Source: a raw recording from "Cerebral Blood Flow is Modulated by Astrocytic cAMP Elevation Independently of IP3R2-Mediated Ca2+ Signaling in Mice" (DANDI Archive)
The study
Astrocytes wrap the brain's blood vessels. The authors ask whether raising astrocyte cAMP changes vessel diameter, and whether this needs calcium release through IP3R2. bPAC, a bacterial enzyme that makes cAMP under blue light, was expressed in mouse cortical astrocytes by AAV.

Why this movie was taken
It is one of many recordings, with different pulse lengths and control mice for comparison; nobody chose it for what it shows. Female C57BL/6j mouse, 10 weeks, bPAC in astrocytes, ketamine-xylazine anaesthesia; somatosensory cortex from above, one-photon macroscope, 560 nm excitation. Left: fluorescence of a red astrocytic calcium indicator (brighter when calcium rises); vessels are dark, single cells not resolved. Right: smoothed brightness change from the first 14 s (mid-grey none, white brighter, black dimmer; -39.1% to +39.1%). Blue light is on from 14.2 to 17.2 s; the even flash then is light leaking into the camera. The clip runs 0 to 89.4 s, 150 frames 0.6 s apart, each averaging 3 raw frames; it is an excerpt (raw frames 255-704 of 1600). Blood volume, movement and bleaching also change brightness; motion and bleaching are uncorrected. Scale not recorded; the view may be rotated or mirrored.

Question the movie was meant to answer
Does the astrocyte calcium signal change after light activation of bPAC, and if so in which direction, when, where and for how long?

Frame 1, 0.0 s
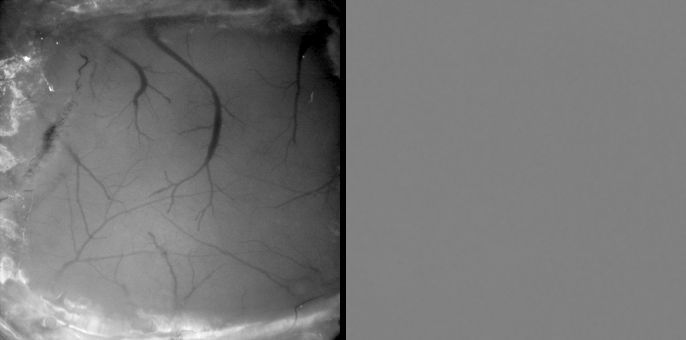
Astrocytes fill the cortex beneath this window as a continuous sheet. Their fine processes contact synapses and their endfeet wrap the vessels, so they sit between neuronal activity and blood supply. The diffuse fluorescence is their pooled calcium indicator. Surface vessels branch and taper across it as dark lines because their blood carries no indicator and absorbs light; the broad, darkest trunks are probably veins, and some of the thinner, longer branches probably arteries.

In other work, astrocyte calcium rises mainly when Gq-coupled receptors generate IP3 and IP3R2 channels release calcium from the endoplasmic reticulum. Cyclic AMP belongs to a separate pathway, acting through PKA and Epac, and whether it feeds into calcium is what this recording can test. Blue light will make bPAC convert ATP to cAMP in the astrocytes themselves, bypassing their receptors.

For now the astrocytes are at rest, with bPAC not yet driven by the light. The change map is evenly grey, including in the close-up, so no patch of cortex departs from its pre-light average. Absolute calcium cannot be read from this, and small events in single cells would be blurred out. Ketamine-xylazine probably helps keep the network quiet, since anaesthetics suppress spontaneous astrocyte calcium signals in other studies.

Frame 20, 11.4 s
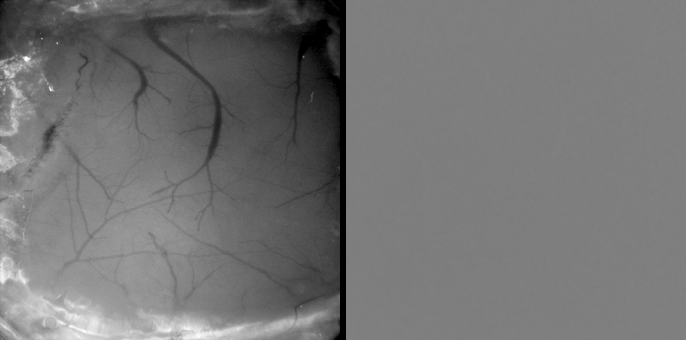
The astrocytes stay at a steady resting calcium level for the whole interval: the change map remains flat grey, within about 1% of its average, with no patch brightening, no wave crossing the cortex and no slow drift larger than the flicker between frames. At the population level, calcium release into the cytosol and its removal by pumps are therefore probably in balance, although unsynchronised events in single cells could cancel out in this blurred signal.

The surface vessels also keep their course and apparent width, and no vessel outlines appear in the map, so there is no visible shift in blood volume or brain position that could pass for a calcium change. Bleaching is too small to separate from the flicker here, though a loss of half a percent or so could be present.

The 560 nm imaging light lies outside the blue range that bPAC absorbs well, so it probably drives little cAMP production. A constant low level of bPAC activity would, however, be hidden within this baseline.

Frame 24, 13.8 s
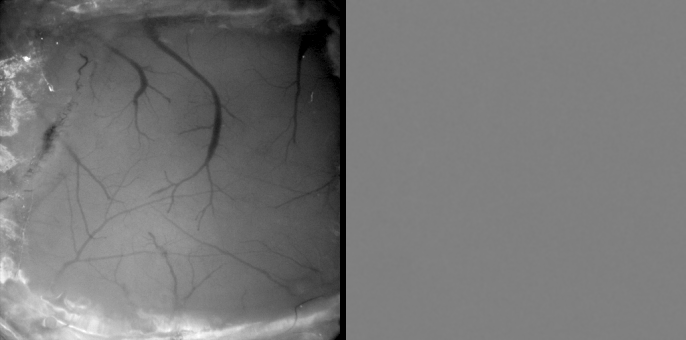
The astrocytes are still at rest just before the blue light: the change map stays flat grey and the vessels keep their course and apparent width. With no rise or fall already under way across the cortex, a large change after 14.2 s would be hard to blame on a trend that began earlier.

The limit is sensitivity. The pooled signal flickers by about 0.4% from frame to frame, so a population calcium change smaller than this would not show, and a small loss of indicator to bleaching could be offset by a slight calcium rise.

When the light comes on, bPAC should begin making cAMP within the astrocytes. Leaked light will add to their calcium signal during the pulse. If the lamp is steady, the leak should be a constant step, so growth beyond that step would already be informative, although the cleanest reading comes once the light ends.

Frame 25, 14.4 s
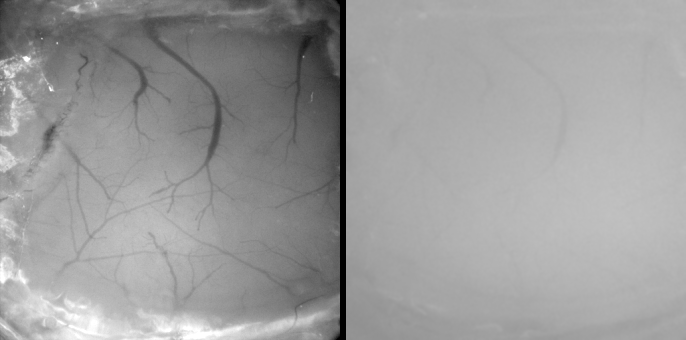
Blue light has now reached the astrocytes, so bPAC should be starting to convert ATP to cAMP, but their calcium response cannot yet be read. The whole field, including tissue beyond the clear cortex, brightens by roughly 10-18% within one frame, with no starting point and no spreading front. That fits light leaking into the camera far better than calcium release, which would have to follow cAMP build-up and downstream signalling and would probably develop more slowly and less evenly. A comparison-group mouse given blue light shows the same kind of even, one-frame step, which vanishes as soon as its light ends.

The larger surface vessels appear in the map as faint darker lines because they brighten less than the cortex around them. Haemoglobin absorbs blue light strongly, so blood probably removes part of the added light, whether it is scattered back or excites tissue fluorescence. The vessels keep their course and apparent width in the raw image, so these lines are not evidence of dilation or constriction. A small early calcium change could still be hidden beneath the flash.

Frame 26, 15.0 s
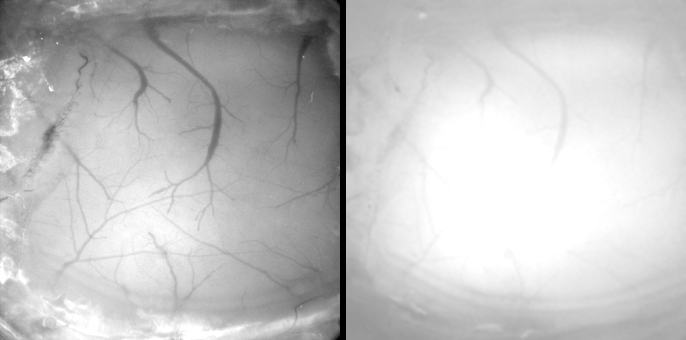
Astrocyte indicator fluorescence now appears to be rising on top of the leaked light, about a second into the blue pulse. The flash at 14.4 s was nearly the same size across the window. The further step has a different shape: it adds roughly 26% on the brighter side of the cortex and 17% on the dimmer side, takes the central cortex beyond the map's +39% limit and adds little in the surrounding tissue. A steady lamp cannot produce a second, differently shaped step, and in another mouse of the study the flash hardly grows between these two frames, so the lamp is already at full strength.

The simplest biological reading is that bPAC has raised cAMP enough for the astrocytes to start releasing calcium. In other work, PKA phosphorylation potentiates IP3-evoked release through IP3R2 (PMC5471599), which offers a possible route. Blue light can also directly brighten some red calcium indicators (PMC3586699), so this frame alone does not prove a calcium rise.

The vessels brighten less than the cortex, as expected without indicator in blood, and keep their course and apparent width, so no dilation or constriction is visible.

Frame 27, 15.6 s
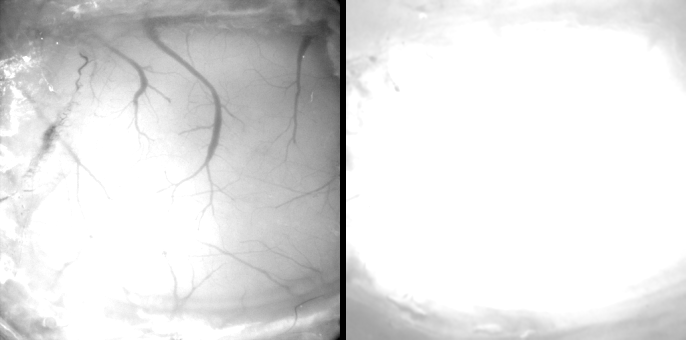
Astrocyte indicator fluorescence is climbing steeply while the blue light is still on. About three-quarters of the field now exceeds the map's +39% limit, with smaller gains in the surrounding tissue. In cortex not yet saturated in the raw image the total is near +54%; subtracting the leak step of about 16% leaves roughly +38%, about twice the value one frame earlier.

Constant leakage would have plateaued, so something in the tissue is building. Calcium release driven by accumulating cAMP would do this, and its start within about a second of the light implies a quick link between cAMP and calcium. Progressive photoactivation of the red indicator is the other candidate, but a comparison-group mouse given 1 s of the same light shows no build-up beyond the flash and no afterglow, which makes it less likely. The clipped map hides any front or local origin.

The fine vessels fade out where the raw image saturates, so their disappearance is not constriction; those still visible keep their course and apparent width.

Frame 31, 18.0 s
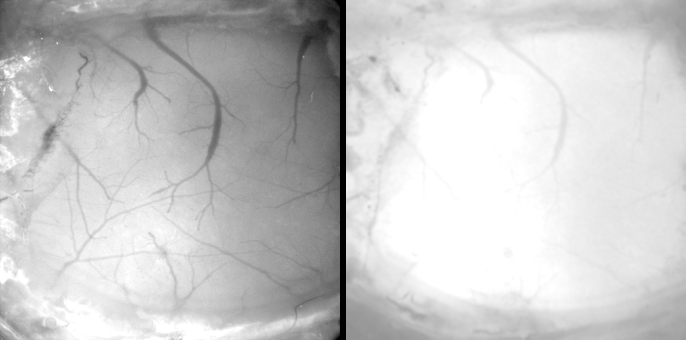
Astrocyte indicator fluorescence has passed its peak but outlasts the blue pulse. In cortex that is not saturated, the signal tops out at about 16.2 s, roughly 43% above baseline once the leak is subtracted, and is already slipping before the light goes off. The sharp drop at 17.4 s, about 17%, matches the leak step at 14.4 s and is therefore mostly the leak ending. At 18.0 s, about 0.8 s after the light, the dimmer side is still near 31% above baseline and a broad patch on the brighter side exceeds +39%.

A cAMP-driven calcium rise is now the likeliest explanation. In this same animal, a 1 s pulse lets the signal go on rising for about a second after the light ends, which neither leak nor a relaxing photoactivated indicator would do; a comparison-group mouse given 1 s of light shows no afterglow at all. That the peak comes at a similar time after either pulse suggests that the release step soon limits itself, perhaps as stores empty or channels inactivate.

Vessels brighten less, as expected without indicator in blood, and show no clear change in width; the fine branches reappear as saturation lifts.

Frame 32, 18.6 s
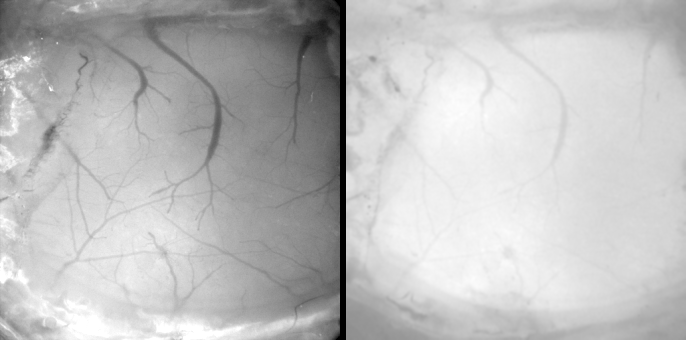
Astrocyte indicator fluorescence is now falling across the whole cortex together, about 1.4 s after the blue light ended. The region that was beyond +39% at 18.0 s is back within range at roughly 33-37%, and the dimmer side of the window has dropped to about 27%, so 4-5% was lost in 0.6 s. With the clipping lifted, the remaining signal forms a smooth, broad plateau with no moving front or local source.

Pumps returning calcium to the endoplasmic reticulum or out of the cell would give this synchronous fall once release has passed its peak. The cAMP itself probably lasts longer, so release seems to be failing or adapting while the messenger is still present. Photoactivated indicator relaxing in the dark would look similar, but its absence after 1 s of light in a comparison-group mouse argues against it as the main cause. Whether the signal settles above baseline, returns to it or climbs again will be more telling.

The surface vessels keep their course and apparent width; their finer branches reappear in the map only because the surrounding cortex is no longer clipped.

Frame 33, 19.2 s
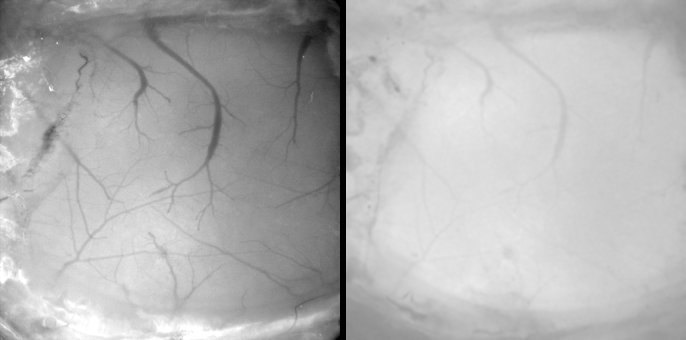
Astrocyte indicator fluorescence keeps falling in step across the cortex, about 2 s after the blue light ended. The brighter side drops from roughly 33-37% to 28-31% above baseline, while the dimmer side falls from about 27% to 23%, so the difference between them is shrinking. The signal that rose most is falling most, each side keeping nearly the same proportion of the other, with no retreating front and no patch of cortex holding its level.

Astrocytes across the sheet therefore seem to be clearing calcium at the same fractional rate, as expected if each cell pumps it back into stores or outward at a rate set by how much remains. A photoactivated indicator relaxing back could share this proportional fall but is not supported by the comparison-group mice. Most of the rise still remains, so a slower calcium component could lie beneath the fast decay.

Extra blood absorbing the 560 nm light could also dim the cortex, but the surface vessels keep their apparent width and such a broad, rapid loss makes this an unlikely main cause.

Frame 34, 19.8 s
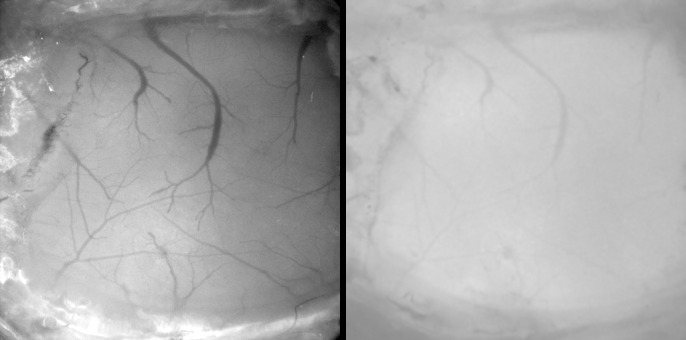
Astrocyte indicator fluorescence is still falling across the whole cortex, now about 2.6 s after the blue light ended. The brighter side drops from roughly 28-31% to 24-27% above baseline and the dimmer side to about 20%, again with no retreating front and no patch holding its level.

Each step is a little smaller than the last, about 5.7% and then 4%, so if the signal is heading back to baseline, its time constant is probably 3-4 s. In other work, photoactivated R-GECO1, one red indicator, relaxes with a half-life under a second (PMC3586699), so this pace is slow for that explanation, although the indicator used here is not named. Astrocytes clearing calcium through pumps fit it better, as would a faster clearance settling onto a slower calcium elevation; where the curve flattens should help separate them.

The surface vessels keep their course and apparent width, so no dilation or constriction explains the dimming.

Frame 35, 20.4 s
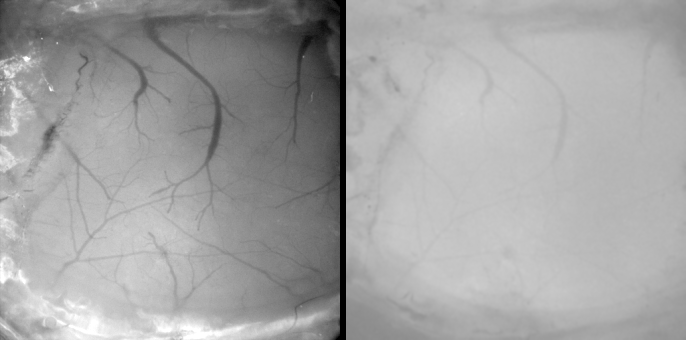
Astrocyte indicator fluorescence keeps falling across the whole cortex, about 3.2 s after the blue light ended. The brighter side drops from roughly 24-27% to 20-23% above baseline, and the dimmer side falls with it to about 17%. No patch holds its level or re-brightens, so a renewed cAMP-driven calcium rise is not visible.

The step is about as large as the one before, so the flattening expected if a fast clearance were settling onto a sustained calcium elevation has not appeared. Astrocytes pumping calcium away after a brief release still fit. The near-steady pace also means that the 3-4 s time constant, which assumed a return to baseline, is provisional: the signal could be heading below it if calcium is falling or extra blood is absorbing light.

The vessels fade in the map as the surrounding cortex dims, but keep their course and apparent width in the raw image, so this is not a calibre change.

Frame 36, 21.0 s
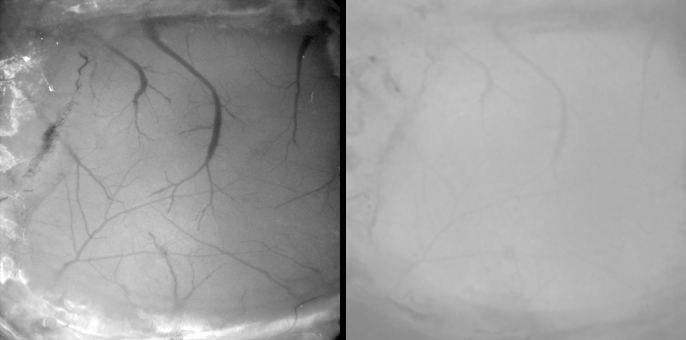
Astrocyte indicator fluorescence has now lost about half the elevation seen at 18.6 s and is still falling across the cortex together, 3.8 s after the blue light ended. The brighter side drops from roughly 20-23% to 17-19% above baseline, with no patch re-brightening. The last step is about 3%, against about 4% for each of the two before, so the decay is beginning to slow. That is what falling calcium should do as less of it remains for the pumps to remove, and it gives no sign of an added, growing loss from blood absorption.

In the map, a long, thin branch, probably an artery, keeps its faint dark outline while many neighbouring vessels fade. Its width in the raw image does not change, and any vessel brightens less than indicator-filled cortex, so the outline is better explained by blood lacking indicator than by dilation.

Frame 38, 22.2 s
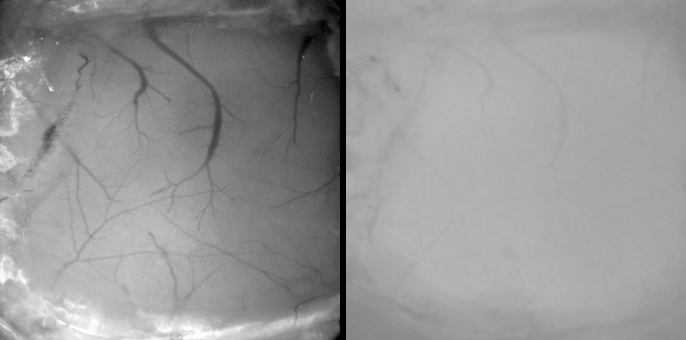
Astrocyte indicator fluorescence is still falling across the whole cortex, but more slowly, 5 s after the blue light ended. The brighter side drops from roughly 17-19% to 14-16% above baseline over 1.2 s, by 1.8% and then 1.1% per frame against about 4% earlier. The signal is slowing more than a single return to baseline with a 3-4 s time constant allows, so a slower component is probably emerging beneath the fast one. Astrocytes may have removed the first burst of calcium while a smaller, longer-lived release continues. No patch re-brightens, so any cAMP still present is not driving a visible new calcium rise.

The long, thin, probable artery keeps a faint outline in the map while several neighbours fade, but its contrast has not clearly grown and the broad trunks also remain outlined. Its width is unchanged, so early dilation is not supported.

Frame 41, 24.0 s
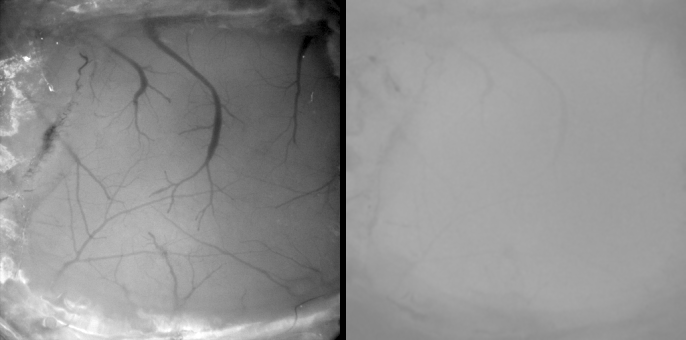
Astrocyte indicator fluorescence keeps falling but is clearly slowing, 6.8 s after the blue light ended. The brighter side goes from roughly 14-16% to 11-13% above baseline in 1.8 s, near 1% per frame, and the dimmer side stays lower at about 9%. A single return to baseline with the 3-4 s time constant would have reached about 7-9%, so the fast decay has a shorter time constant, about 2 s, and is giving way to a slower component. Lingering astrocyte calcium, held up by cAMP that outlives the light, could supply it; nothing re-brightens.

The outline of the long, thin, probable artery has faded to little more than the flicker, and the trunks have faded with the dimming cortex. That is what blood without indicator should show, and no vessel has changed width, so there is no evidence of extra blood or early dilation.

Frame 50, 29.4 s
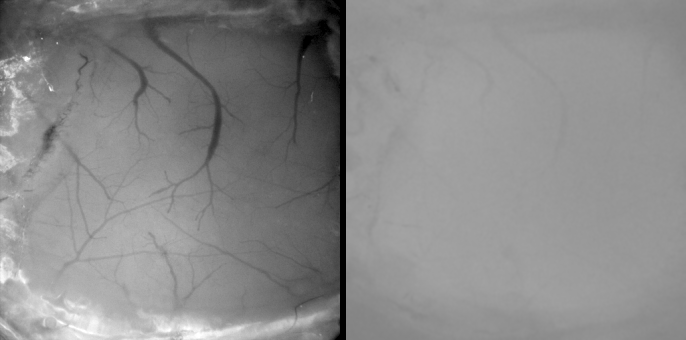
Astrocyte indicator fluorescence is now declining only slowly, so a longer-lived elevation has separated from the fast decay. The brighter side hovers at 12-13% until about 26.4 s, then eases to roughly 9-10% above baseline by 29.4 s, 12 s after the light ended. Continuing a 3-4 s decay would have left only about 2-3%, so a single return to baseline is excluded.

The slow part could be astrocyte calcium kept raised by lingering cAMP, with release and clearance nearly balanced. The comparison-group mice sit slightly below their baseline at this stage, so a slowly relaxing photoproduct is a poor explanation. The dimmer side remains lower and no wave or local source appears, so the sheet is still behaving as one population.

The probable artery's outline comes and goes within the flicker of the map and is nearly lost at 29.4 s. The brain has not shifted measurably and no vessel widens, so neither movement nor dilation is needed to explain it.

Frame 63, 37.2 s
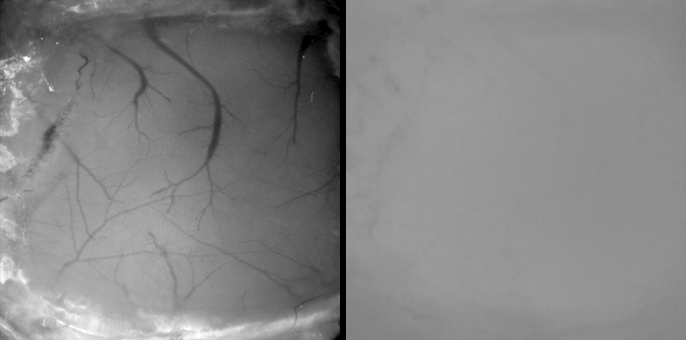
Astrocyte indicator fluorescence is still elevated 20 s after the blue light, but the slow component is draining away. The brighter side dips to about 9% near 30.6 s, lifts briefly to 11% at about 32.4 s, then slips to roughly 6-8% by 37.2 s, with the dimmer side near 5%. The lift appears at the same moment in tissue outside the window, so it is probably a flicker of the whole field rather than renewed calcium release. No wave appears, and the fall is a decaying tail rather than a sustained plateau.

In other work, activated bPAC returns to its dark state over roughly 10-20 s, and phosphodiesterases then remove the cAMP. Astrocyte calcium held up by cAMP could fade at about this pace as clearance overtakes release. Bleaching probably contributes a smaller part: the comparison-group mice dim by just under 1% per 10 s, against nearly 3% here.

The broad trunks nearly vanish from the map as the cortex dims, and the faint outline of the probable artery is within the flicker. No vessel changes width, so dilation is not supported.

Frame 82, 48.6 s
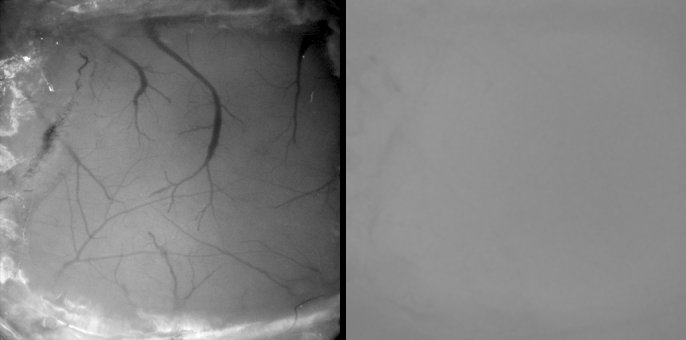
Astrocyte indicator fluorescence lingers above baseline and is fading very slowly, 31 s after the blue light ended. The brighter side moves only from roughly 6-8% to 5-6% between 37.2 and 48.6 s, with a small upward flicker at 39.0 s, and the dimmer side falls from about 5% to 3%. The drain has slowed to about 1.6% per 10 s, and as the comparison-group mice lose just under 1% per 10 s without any response, about half of it could be bleaching. No wave or local source appears.

Much of the activated bPAC should have returned to its dark state by now, so phosphodiesterases are probably outpacing cAMP production. A small calcium elevation could outlast it through PKA phosphorylation or slow store refilling. The comparison-group mice are about 3% below their own baseline by this time, so a long-lived photoproduct of the indicator is not needed and the real elevation here may be larger than it looks.

The faint vessel outlines come and go with the brightness of the whole field. The brain does not shift measurably and no vessel changes width.

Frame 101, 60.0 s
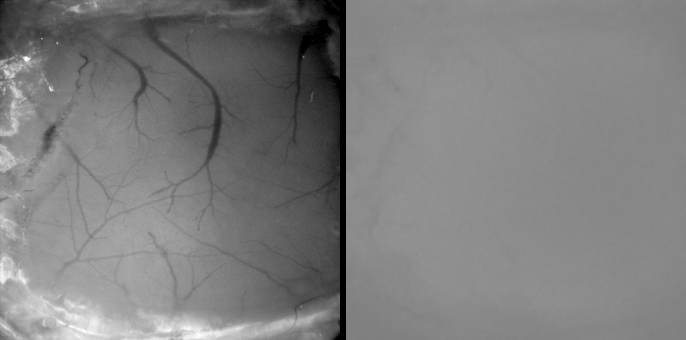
The astrocyte sheet has barely changed over these 11 s. Indicator fluorescence stays slightly above its pre-light level 43 s after the blue pulse. The brighter side reads roughly 4-5% above baseline and the dimmer side 2-3%. It dips by 1-2% near 56 s and recovers by 59 s, together with tissue outside the window, so this is probably flicker. No region re-brightens alone, no wave crosses the cortex, and the signal does not fall below baseline.

With bPAC probably back in its dark state, ongoing cAMP synthesis becomes a less likely support for this residue. Calcium handling altered by PKA could outlast the cAMP. Bleaching probably hides part of the elevation: by this time the comparison-group mice have dimmed to about 4% below their baseline, so a signal that holds still while indicator is lost implies more calcium than the raw value suggests. The rate of bleaching in this animal is not known.

A dim strip persists beside the damaged-looking tissue at the window margin, where uneven labelling is more likely than local calcium loss. The surface vessels keep their course and width, so no lasting dilation or constriction is visible.

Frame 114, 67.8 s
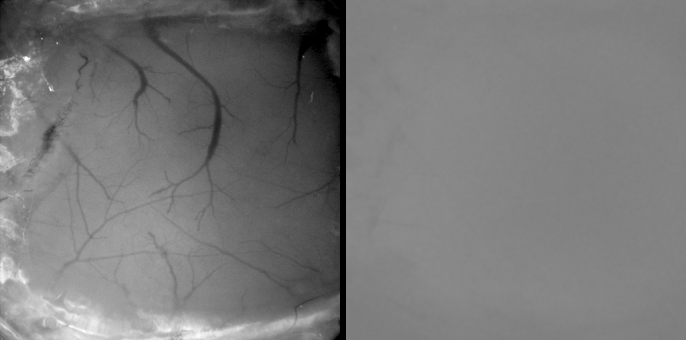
Astrocyte indicator fluorescence has almost returned to its pre-light level, 51 s after the blue pulse ended. The brighter side slips from roughly 4-5% to 2-3% above baseline, mostly between 60.0 and 65.4 s, while the dimmer side is now within 1% of it. The sheet falls together, with no wave, local source or clear undershoot, so there is no sign of a delayed calcium rise or fall.

The residue is therefore still draining, by about 2.4% in 8 s. That is faster than the comparison-group mice lose signal to bleaching, so astrocytes are probably clearing the last excess calcium as the effects of cAMP fade, although flicker of the whole field is large enough to exaggerate the step.

Trunk outlines surface briefly at 61.2 s and then fade. The brain does not shift measurably and no vessel changes width, so this is not a vascular response.

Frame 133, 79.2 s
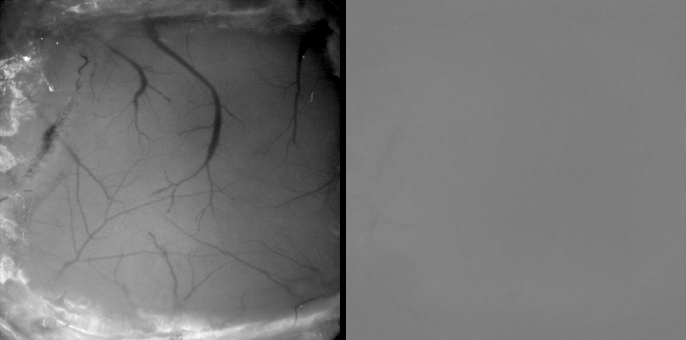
The astrocyte sheet is now at about its pre-light fluorescence, 62 s after the blue pulse. The brighter side falls to within about 1% of baseline by 70-71 s, lifts to just under 2% near 77 s with the rest of the field, and is back at baseline by 79.2 s; the dimmer side sits just below it. No wave, local re-brightening or clear undershoot appears.

The raw elevation has therefore reversed, but this does not show that calcium is fully back at rest. The comparison-group mice have lost about 5% of their fluorescence by this time without any response, so if bleaching here is similar, a few percent of calcium elevation could remain hidden beneath it. Nor does a normal calcium signal show that cAMP is back to rest.

Beside the damaged-looking margin, the dim strip and a thin, short vessel stay faintly outlined, though the vessel varies in strength. Local dilation is unlikely, as no measured vessel widens.

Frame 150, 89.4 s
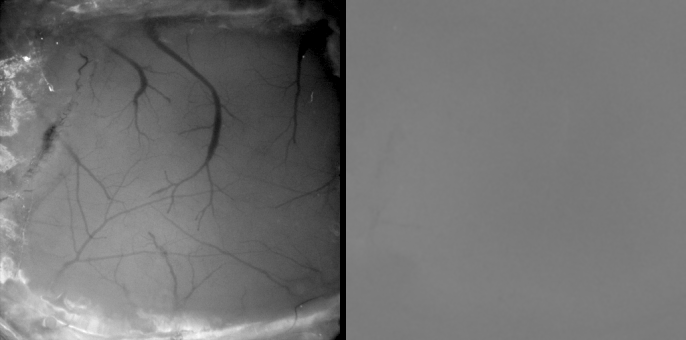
The astrocyte sheet has slipped slightly below its pre-light fluorescence, 72 s after the blue pulse. The brighter side reads about 1% below baseline and the dimmer side about 2% below, and tissue outside the window falls just as much. Bleaching explains this better than calcium falling below rest: the comparison-group mice end about 6% below their own baseline, so some calcium elevation could even remain here. No wave or late rebound appears, and the dim strip by the damaged-looking margin and the surface vessels' widths are unchanged.

Overall, the signal began to rise within about a second of the blue light, peaked before the light ended, lost half its 18.6 s elevation by about 21 s and drained slowly over the next minute. Comparison-group mice given shorter pulses show only the flash, and a 1 s pulse in this same animal gives a response that keeps growing after the light, so astrocyte calcium driven by cAMP is the best explanation. Mice lacking IP3R2 would test the calcium source.

